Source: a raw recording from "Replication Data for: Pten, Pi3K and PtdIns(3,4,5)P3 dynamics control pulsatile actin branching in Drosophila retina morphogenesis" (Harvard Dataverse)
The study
The authors film live Drosophila retinas (pupal, inferred; exact age not recorded) and compare wild-type eyes with eyes in which Pten, Pi3K or Rac is altered, using reporters of junctions, F-actin, myosin II, Abi, PIP3, Rac1, Pi3K and Pten. Pi3K makes the membrane lipid PIP3 and Pten removes it.

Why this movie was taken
It is one of several recordings of the same reporter in pten3 mutant eyes, collected beside wild-type and Pi3K21B mutant eyes. The eye is mutant for pten3 (EGUF method). Grey shows ubi-GFP::Abi, a WAVE regulatory complex subunit. It is a single-panel confocal, face-on view of ommatidia; in general each has four cone cells inside two primary pigment cells, surrounded by lattice cells and bristles. There are 64 frames about 60 s apart, 0 to 63.0 min; 0.106 µm per pixel is recorded, but the images were downscaled. No stimulus is recorded. Frames are z-aligned, Gaussian-smoothed z projections at fixed contrast, so depth is lost. The eye is curved and the slab thin: dark areas, changes in visible area or fading can reflect focus drift or bleaching, and whole-field jumps are probably stage, focus or animal movement. Brightness is not comparable between movies.

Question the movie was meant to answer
Where is Abi found in the cells of a pten3 mutant retina, and does its level or distribution change over about an hour?

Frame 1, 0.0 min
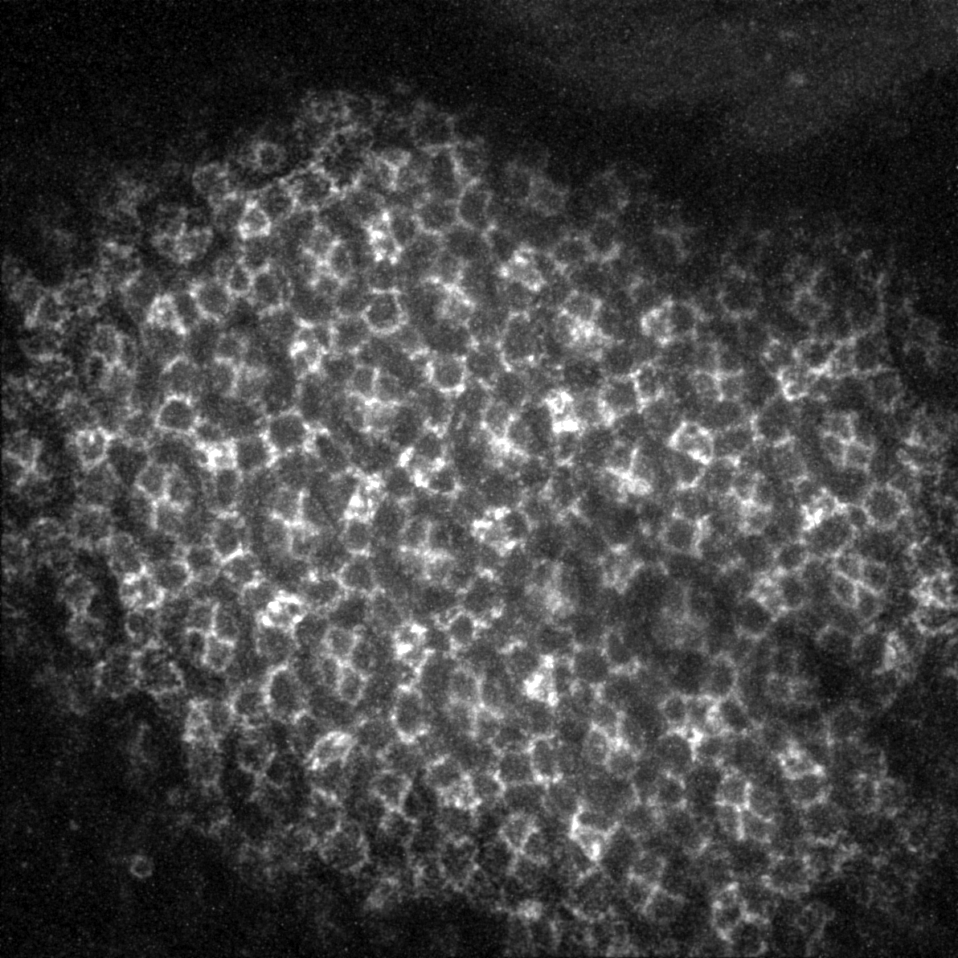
The pten3 mutant retina is holding the Abi subunit of the WAVE complex mainly at cell borders, where the complex can drive Arp2/3 to build branched actin. In a pupal eye, each lens unit has four cone cells wrapped by two primary pigment cells, and lattice cells and bristle groups fill the space between units. As these cells mature they remodel and narrow their contacts, with myosin II pulling contacts shorter and protrusive actin helping them expand again. Pi3K makes PIP3, which, with active Rac, can help recruit and activate WAVE; Pten removes it. Losing Pten should therefore raise PIP3, and the movie asks whether Abi's place or level then shifts.

Here Abi outlines most small cells between the units and leaves their interiors dimmer. Cone-cell quartets show up as crosses where the four cells meet, while the primary pigment cells around them are comparatively dark. The strongest Abi sits in compact clusters between units, probably bristle groups, though overlapping membranes in the projection could add to them. The lattice still looks many-celled and irregular, which could reflect a young stage, the mutation or both. Abi marks where the complex is, not whether it is active, and one frame cannot show turnover.

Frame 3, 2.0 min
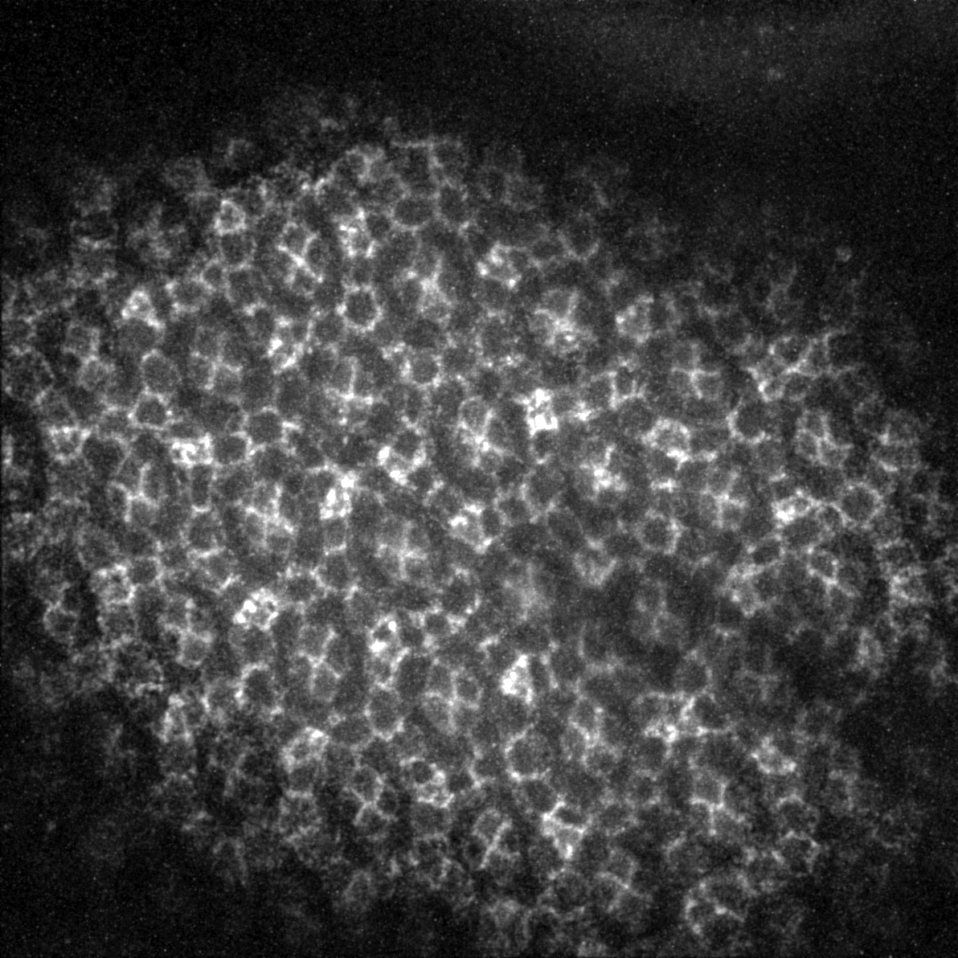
Over these two minutes the retina keeps Abi in the same places: cell borders, the crosses between cone cells, and the compact clusters between ommatidia. The same quartets and clusters can be followed through the interval with their neighbours in place, so I see no clear cell rearrangement. The whole epithelium moves sideways together, mostly in the second minute, and its upper edge fades, which fits movement of the animal or focus on a curved eye rather than loss of Abi.

Along individual lattice borders, Abi is patchy, and its brightest stretches change from one minute to the next. In this epithelium, contacts are known to lengthen and shorten in pulses as protrusive actin and myosin II alternate, so WAVE complex probably comes and goes at these edges. The focal shift could produce similar flicker, however, so these frames do not establish recruitment. The stable overall pattern suggests that high PIP3, expected without Pten, is not rapidly redistributing Abi on this timescale.

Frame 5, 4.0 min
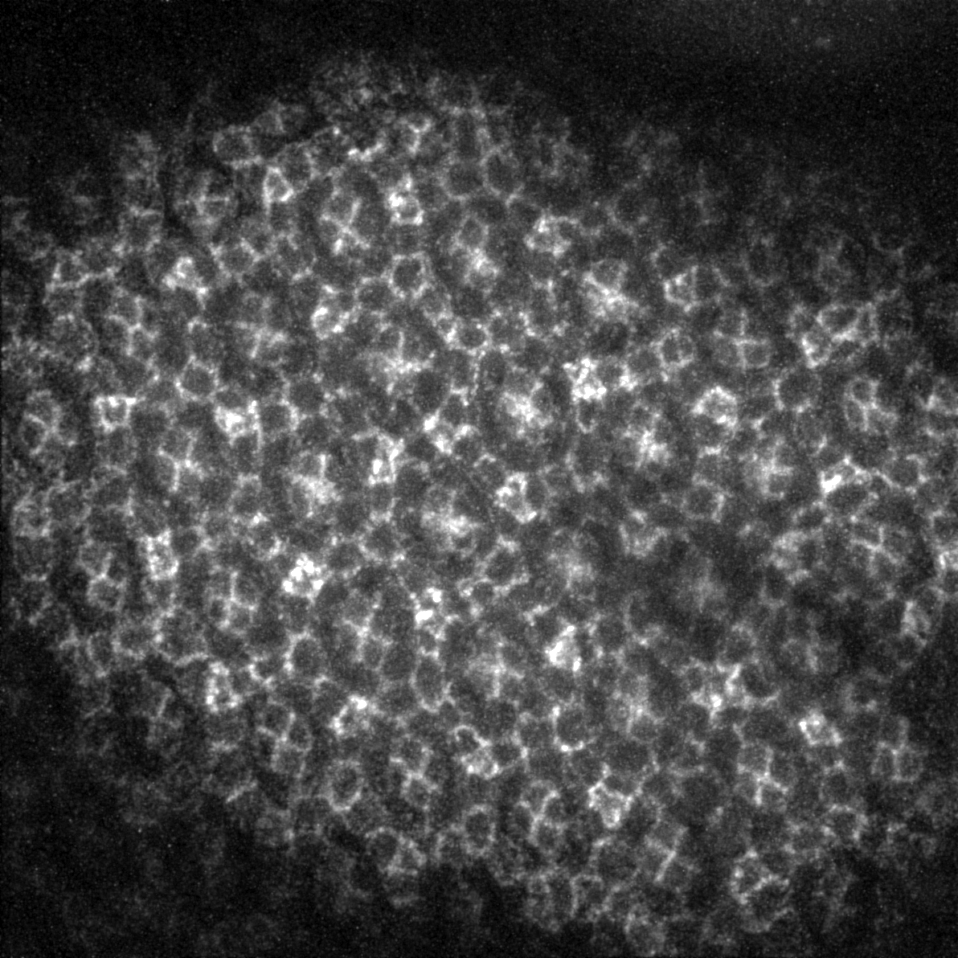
The pten3 mutant retina keeps its Abi arrangement through this interval, and what changes is mainly the depth at which the cells are sampled. Tissue position alters little in the first minute. In the second, the whole epithelium jumps together while clusters, quartets and neighbouring lattice cells keep their relative places, so no cell rearrangement is evident. Abi-outlined cells reappear along the upper rim and the visible signal rises at once, which supports the earlier reading that their fading was focus rather than loss of protein.

Nearly all the cone-cell quartets I can follow lose sharpness at the jump. In the centre several become a hazy Abi patch, while those nearer the rim soften but keep recognisable crosses and nearby lattice borders stay defined. Abi has probably not left the cone-cell contacts, because so many quartets blur together in the minute of the jump. Cone-cell contacts may lie at a slightly different depth from lattice contacts, so a small focal shift would blur them first. Abi remains border-enriched and strongest in the presumed bristle groups, with no sign of net recruitment or loss that can be told from focus.

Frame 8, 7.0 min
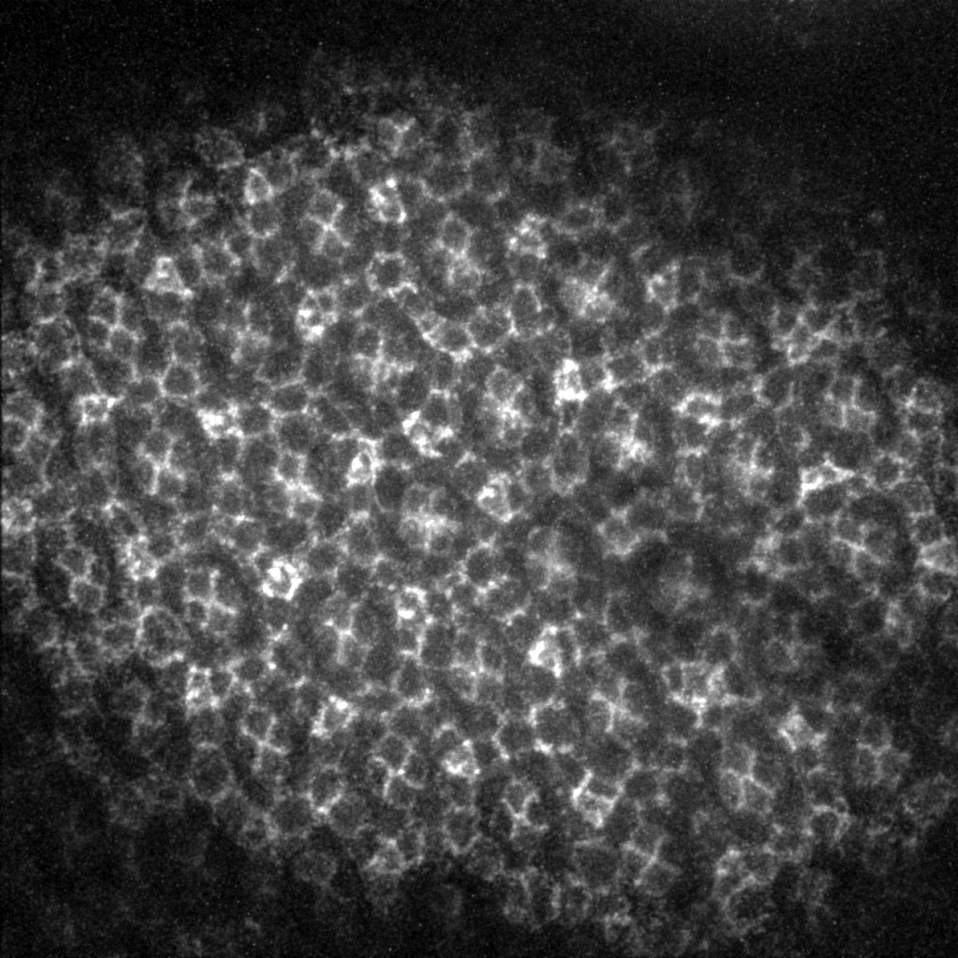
The pten3 mutant retina keeps Abi at lattice borders, cone-cell contacts and the compact clusters, with no net gain or loss I can separate from focus. The epithelium drifts sideways as a sheet over these three minutes, and the clusters and quartets I can follow keep their neighbours.

The clusters now show more structure. One bright group in the central lattice goes from a patchy mass to an Abi-rich ring around a bright core, and another nearby also opens into a small ring. That is what a bristle organ would look like in cross-section, with a socket cell wrapped around a shaft cell, so it strengthens the bristle reading. Closely packed membranes probably contribute to the high signal there, alongside any real Abi enrichment. Because the ring emerges gradually during drift, a change in the sampled depth explains it better than Abi relocating.

Single lattice contacts behave differently. On one, below the bristle group left of the central quartet, Abi gathers from a short line at 5 min into a compact spot by 7 min, while the borders around the same cells stay outlined. A focal shift should not redraw one contact alone, so this may be local turnover of the WAVE complex.

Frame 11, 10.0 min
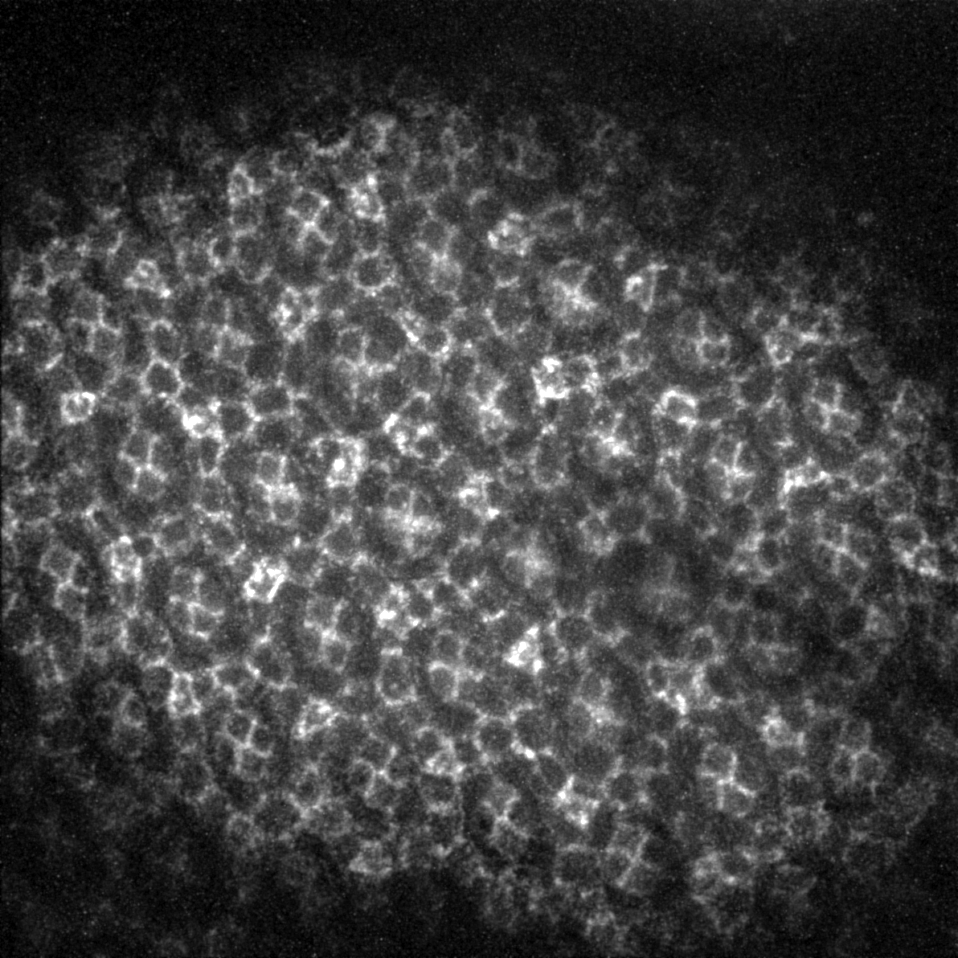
The pten3 mutant retina still concentrates Abi at lattice borders, cone-cell contacts and the presumed bristle groups, while the sheet drifts slightly. I see no completed cell rearrangement and no net gain or loss of Abi.

The bristle groups change shape, but not in step. One in the central lattice broadens by 10 min into a ragged Abi-rich rim around a bright core, whereas the small ring that had opened nearby loses its outline and becomes a branched, three-armed patch. The group below and left of the central quartet is by now a ring, around a spot at 9 min and around a dark centre at 10 min. Such unlike changes argue against a shared surge or loss of WAVE complex. Tilt of the curved eye could slice each group differently, though local membrane remodelling remains possible.

The lattice changes locally too. The Abi spot on the contact below that lower-left group thins back to a fine line by 9 min. Farther up, beside the quartet above the central ring-shaped group, a tiny Abi-outlined profile between two lattice cells fills in to a patch by 8 to 10 min. It could be a small cell narrowing its apex, or a fold of membrane leaving the slab.

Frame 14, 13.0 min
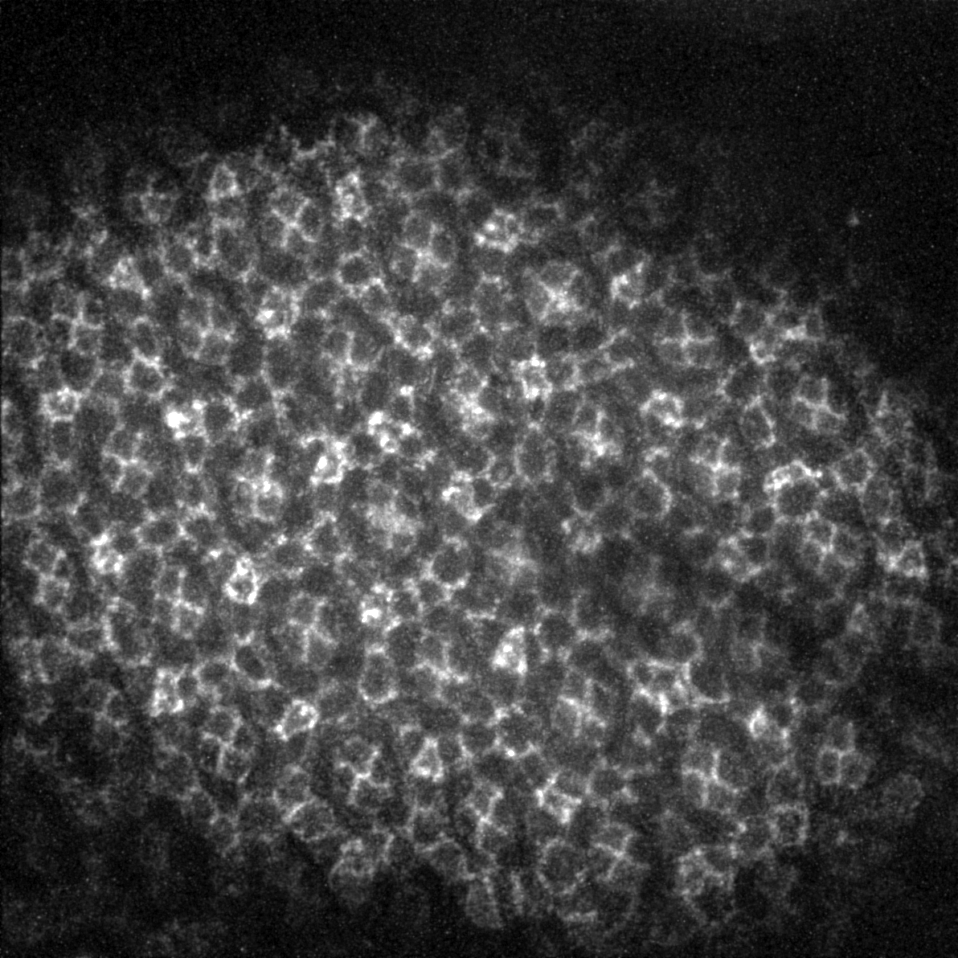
The pten3 mutant retina keeps Abi at the same lattice borders, cone-cell contacts and bristle groups, and I see no clear neighbour exchange as the sheet drifts sideways. The clearest changes are in the cone cells, and they depend on position. A central quartet loses its cross gradually and becomes a hazy Abi patch by 13 min, while several quartets toward the upper rim gain sharper crosses and cells along the lower rim become better outlined. On a domed eye, a slab moving slightly deeper would probably do this, leaving the central contacts while reaching those on the slope, so I would not call it Abi redistribution.

Among the bristle groups, the one below and left of the central quartet, already a ring at 10 min, draws in to a narrower Abi-rich ring around a dark centre by 13 min. The nearby group keeps its bright core while its rim becomes less complete. The persistent core suggests a stable structure, perhaps the shaft-cell membrane, rather than a brief WAVE burst.

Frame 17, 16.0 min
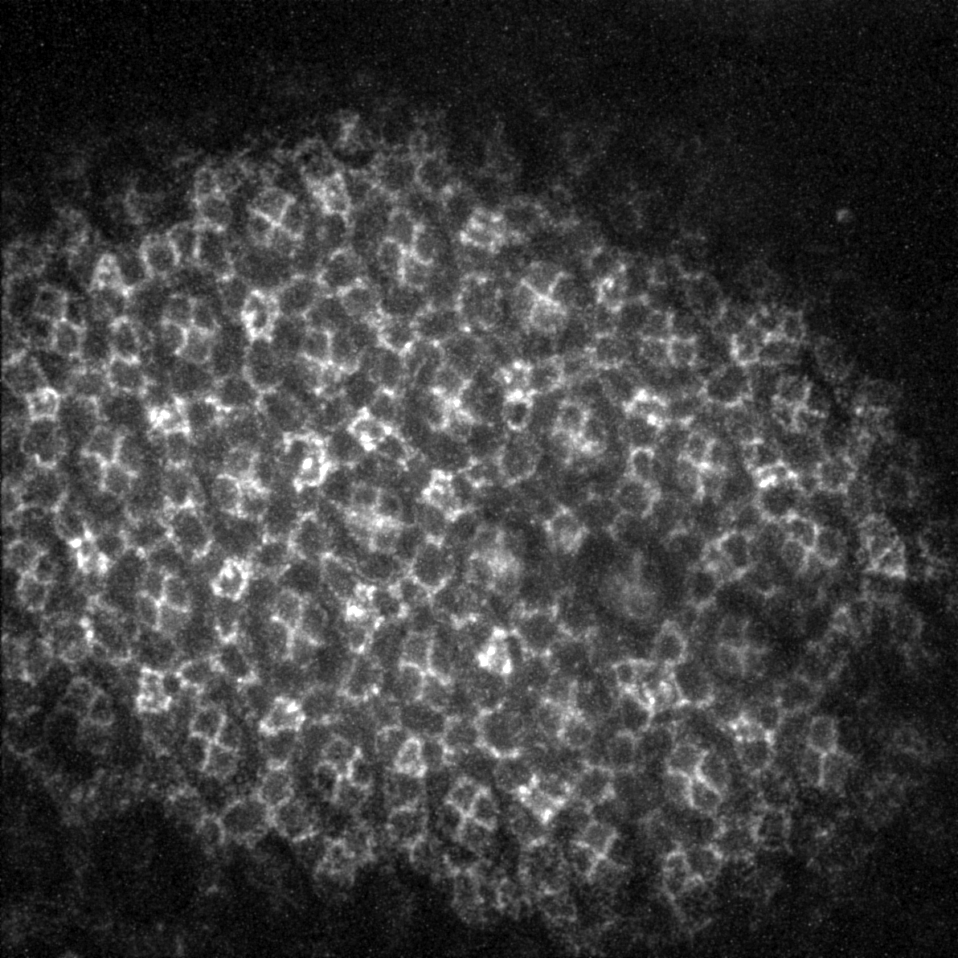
The pten3 mutant retina keeps Abi at the cone-cell contacts even when their crosses blur. The central quartet that had become a hazy patch regains a cross by 14 to 15 min, and by 16 min its cone-cell outlines show too, as cells along the lower-left rim fade. This reverses part of the previous change, as expected if the slab moved back toward the shallower centre of the dome, perhaps with some tilt because upper quartets stay sharp. The quartet farther right remains hazy.

One central bristle group keeps its compact Abi-rich core in every frame while the rim around it opens from a ragged patch into a wide ring. Three minutes of persistence favours a stable structure, such as a shaft cell inside its socket, over a WAVE burst, though Abi could still turn over within it. A group nearer the upper rim loses its bright spot and becomes a hollow ring, so the groups still do not change in step. Lattice cells keep their neighbours, with no net Abi change.

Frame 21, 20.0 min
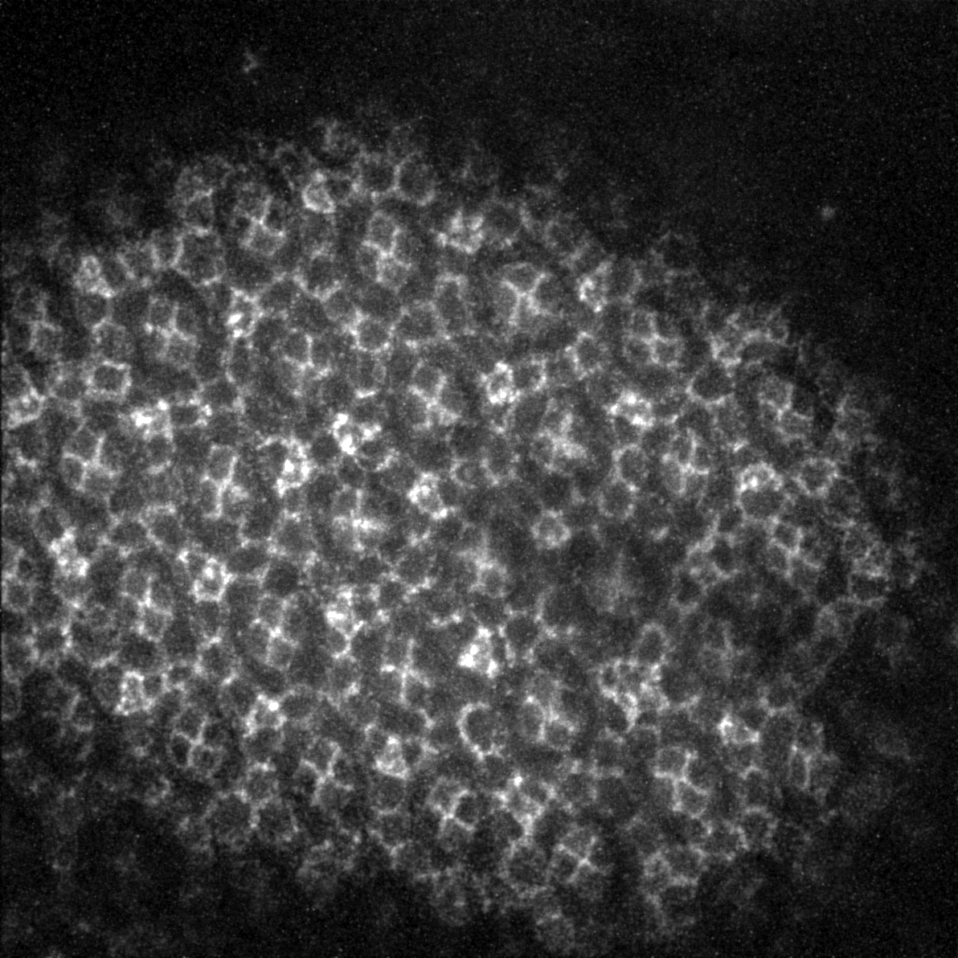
The pten3 mutant retina keeps Abi at the same cell borders, and the cone-cell contacts become better defined. The central quartet's hazy cross sharpens from 18 min, with one arm especially Abi-rich, and its left neighbour resolves into a cross with a long middle contact. A better match of slab to apical contacts probably explains most of this; selective WAVE recruitment to one arm remains possible.

The central bristle group's wide rim draws in around its Abi-rich core, which touches the rim at 19 min but is present in every frame. That persistence favours a lasting structure such as a shaft in its socket. The group below and left keeps its ring and shows an Abi-rich spot inside, most clearly at 18 and 20 min.

The lattice is changing under this steady pattern. A cell below the lower-left bristle group narrows its apex by about 15% over these four minutes, continuing a decline, while a small cell beside the group below the central quartet widens by nearly a third. Such opposite changes suggest that individual lattice cells are contracting and expanding, as pulsing contacts would make them do, though tilt could contribute. I see no clear neighbour exchange or net Abi change.

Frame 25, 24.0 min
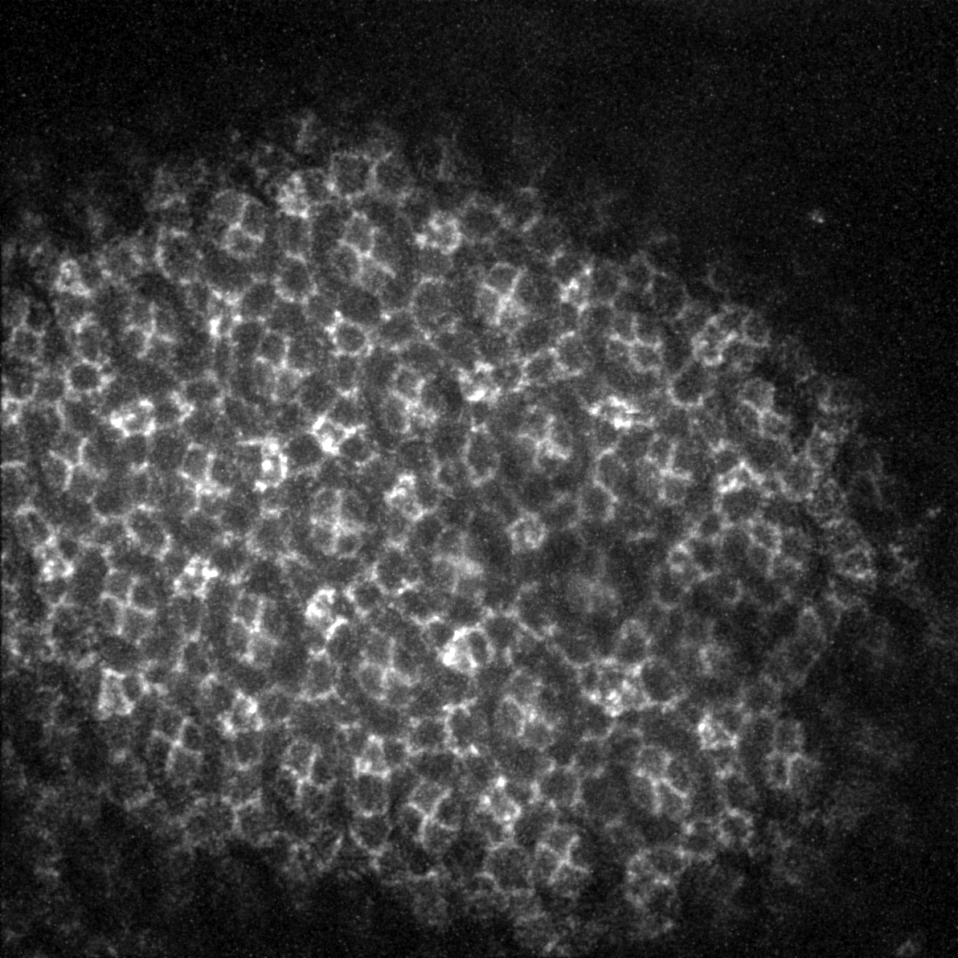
The pten3 mutant retina still holds Abi at cell borders and bristle groups, and the strong arm seen earlier in the central cone-cell quartet does not last. By 21 to 22 min its arms look more even, and by 24 min the cross is fainter but still clear, with rounded cone-cell outlines around it. A shift in sampled depth explains this better than WAVE recruitment to one contact.

One lattice contact does gain Abi. Above the ring-shaped bristle group, beside the next quartet, two lattice cells meet at a contact whose Abi climbs steadily above the surrounding tissue, reaching about a third more by 24 min than it had at 13 to 17 min, while neighbouring borders do not follow. The rise is gradual and confined to one contact, so local recruitment of WAVE complex is more likely here than focus.

The bristle group above and left of the central quartet keeps an Abi-rich spot in every frame while its rim opens at 21 min, narrows and partly reopens, which supports a lasting core, perhaps a shaft cell. The group below and left instead loses its ring, becoming a broken patch by 24 min. The lattice cell below it reaches its narrowest at about 21 min and begins to widen. I see no clear net Abi change across the sheet.

